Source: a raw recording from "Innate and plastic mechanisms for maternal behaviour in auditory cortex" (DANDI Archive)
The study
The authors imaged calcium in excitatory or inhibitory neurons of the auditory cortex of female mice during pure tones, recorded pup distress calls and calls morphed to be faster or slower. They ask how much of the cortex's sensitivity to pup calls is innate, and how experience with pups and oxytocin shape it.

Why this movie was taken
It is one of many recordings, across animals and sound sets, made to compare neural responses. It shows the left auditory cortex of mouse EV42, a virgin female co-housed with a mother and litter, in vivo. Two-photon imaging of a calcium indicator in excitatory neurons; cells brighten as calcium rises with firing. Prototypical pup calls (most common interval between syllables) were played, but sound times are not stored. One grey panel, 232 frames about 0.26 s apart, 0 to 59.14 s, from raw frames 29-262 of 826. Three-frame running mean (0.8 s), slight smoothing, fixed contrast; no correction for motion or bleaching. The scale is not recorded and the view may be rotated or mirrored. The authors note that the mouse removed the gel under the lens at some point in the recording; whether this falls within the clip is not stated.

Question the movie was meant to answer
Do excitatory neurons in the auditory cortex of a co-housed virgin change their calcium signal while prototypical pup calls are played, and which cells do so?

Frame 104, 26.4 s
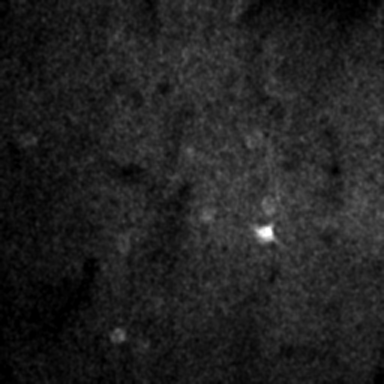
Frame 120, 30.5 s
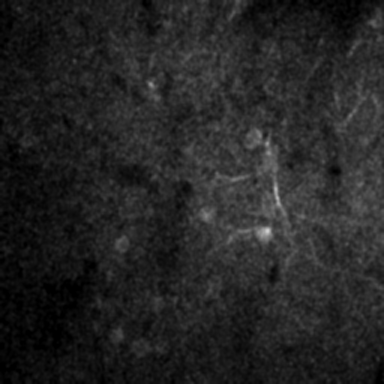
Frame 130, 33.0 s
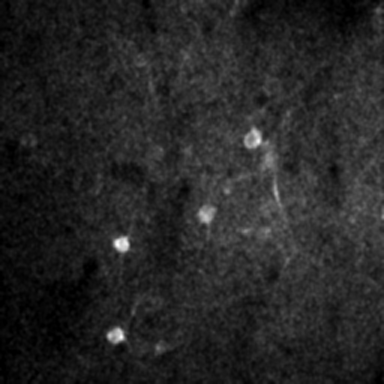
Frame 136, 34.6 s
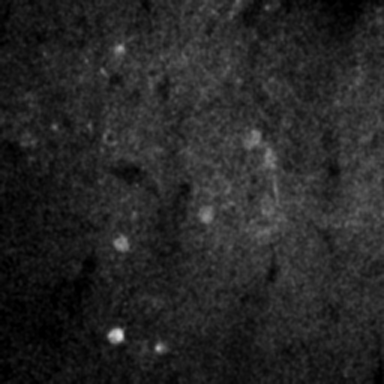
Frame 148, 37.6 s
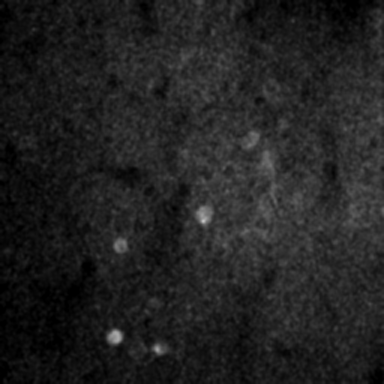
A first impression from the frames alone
Four separated neurons brighten within about two seconds, with the upper far-side cell leading. The frames show the upper far-side neuron glaring by about 32 s. The ring-like cell, lower far-side neuron and central neuron then brighten together near 33 s. They fade in a different order, with the ring-like and central cells first and the lower cell last. Spike-driven calcium entry and clearance can produce such rises, whereas one shared depth shift should not give staggered fades. Recruitment by a common input such as a call, arousal or movement is inference. The depth shift at 31-32 s leaves the leading cell's onset the least secure.

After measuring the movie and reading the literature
Four hearing-cortex cells brighten within two seconds
In one mouse hearing pup calls, four well-separated auditory-cortex cells brightened within about 1.3 seconds of each other, one ahead of the rest; three of the four did something similar in one of two other recordings of the same cells, no more often than chance would give, so this looks like ordinary group firing whose trigger is unknown.

What cannot be tested comes first: there is no z-stack, no sound log and no behavioural record, so the cause of this event is open.

In this clip from one pup-experienced virgin mouse, four well-separated excitatory cells brighten close together. The upper-left cell starts at 31.5 s, the central cell at 32.5 s, and the ring-like and lower-left cells at 32.8 s. All four rise far above their own baseline scatter. They fade in the order the reader gave: central and ring first, lower last. The lower cell soon fires again with the central one.

The main worry was focus. The tissue drifts slowly, but a background-texture test finds no step at the event, though it does flag a later moment when fine processes visibly come into view. Displacement is half a pixel and cell widths hold. Background around the four cells rose at most 36 units against 567 or more in the cells. Some other cells did change: the star-shaped cell kept fading, and the tapered and oval cells rose slightly. I conclude that these are calcium transients, including that of the leading cell.

Whether they share a cause is less certain. Moments when several cells start together are commoner than chance across this clip, even with this event removed (24% of frames against 14-17%). Yet this event is no more crowded than those near 9 and 56 s, and such a peak is not rare by chance. The foursome's own chance is near 1%, uncorrected for being picked by eye.

Two other recordings show the same cells. In one (585), the upper cell again starts first, then the lower and central cells, but the ring cell barely changes; chance alone gives such a triple about a quarter of the time. In the other (588), nothing similar occurs. In three other mice, an automatic clustering test did not exceed chance. So a loose recurrence in this one mouse is possible but not shown, and the four are not shown to be a fixed group.

One side lead is a pair: the upper-left and a dim lower-right cell often start together in three recordings, though not significantly in the third alone.

The source paper could not be opened. Variable groups of co-active auditory-cortex neurons, with and without sound, are established (PMC6737089; PMC6017807). The observation is sound; a common input is plausible and unproven; a call, arousal, movement or spontaneous firing cannot be separated. It is ordinary. Recovered stimulus logs aligned to the full raw recordings would settle the rest.

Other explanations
1) Independent rises that happened to overlap: about 33%. For: chosen by eye; no convincing repeat of the four; partial repeat in 585 is within chance. Against: excess clustering remains after removing the event.
2) Depth shift as cause of the four rises: about 7%. For: slow drift is real; dendrites and the tapered cell come up from about 29 s; tapered and oval cells rise slightly. Against: texture, position and width tests. The upper cell's onset shows no texture step either.
3) Within shared drive, response to a pup call: cannot tell; not excluded. No regular period in summed rises (autocorrelation at most 0.15), and sound times are missing.
4) Within shared drive, movement or arousal, including the gel removal: cannot tell. No large displacement in the main clip, but no behavioural record.
5) Upper cell drives the others: under 3%. An upper-first triple occurs 2 times in the main movie, 1 in 585, 0 in 588, out of 8, 11 and 7 upper-cell onsets. In the earlier main case the lower cell is simultaneous, and a lag near 1 s is far longer than synaptic delay.

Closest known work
Nearest: PMC6737089 (opened): two-photon imaging of mouse auditory cortex; groups of neurons active together spontaneously and during tones, highly variable in size, with diverse tuning. Same: variable co-active groups. Differs: 30 Hz, known tones, no pup calls. Left as new: only this one instance, in a pup-experienced virgin during calls; no new principle.
PMC6017807 (opened): rat auditory cortex electrodes; stable co-firing ensembles at about 10 ms, about 72% matched between spontaneous and evoked. Differs: timescale and anaesthesia; the foursome here is not shown to be stable.
PMC10372447 (opened): mouse layer 5 auditory cortex clusters in sound-aligned trials. Differs: alignment to sound.
PMC8387235 (opened): photometry and single units with pup calls in co-housed virgins; no cell-resolved co-activation in the passages read.
PMC13431271 (not opened, abstract only): auditory cortex activity during retrieval.
PMC7318612 (not opened, abstract only): z-motion artefacts.

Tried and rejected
A regular trial-like period: none clear. Focus step at the event: not found, with a positive control; 585 had no clear step either (lowest z -1.97) but its frames shifted 2-3 px. The four as a fixed ensemble: ring has 1 onset in the main movie, 0 in 588, and 12 mostly small ones near threshold in 585. Lower plus central as a stable pair: 3 in the main movie (p=0.018), but 1 and 0 in the others (p=0.48 together). Lower plus ring: p=0.02 in 585, resting on weak ring onsets. Single crowded second as exceptional: p changes with window from 0.02 to 0.33. My first draft's ROI alignment in 585 and 588 was off by several px; the re-centred run revealed the partial repeat that I had scored as absent.

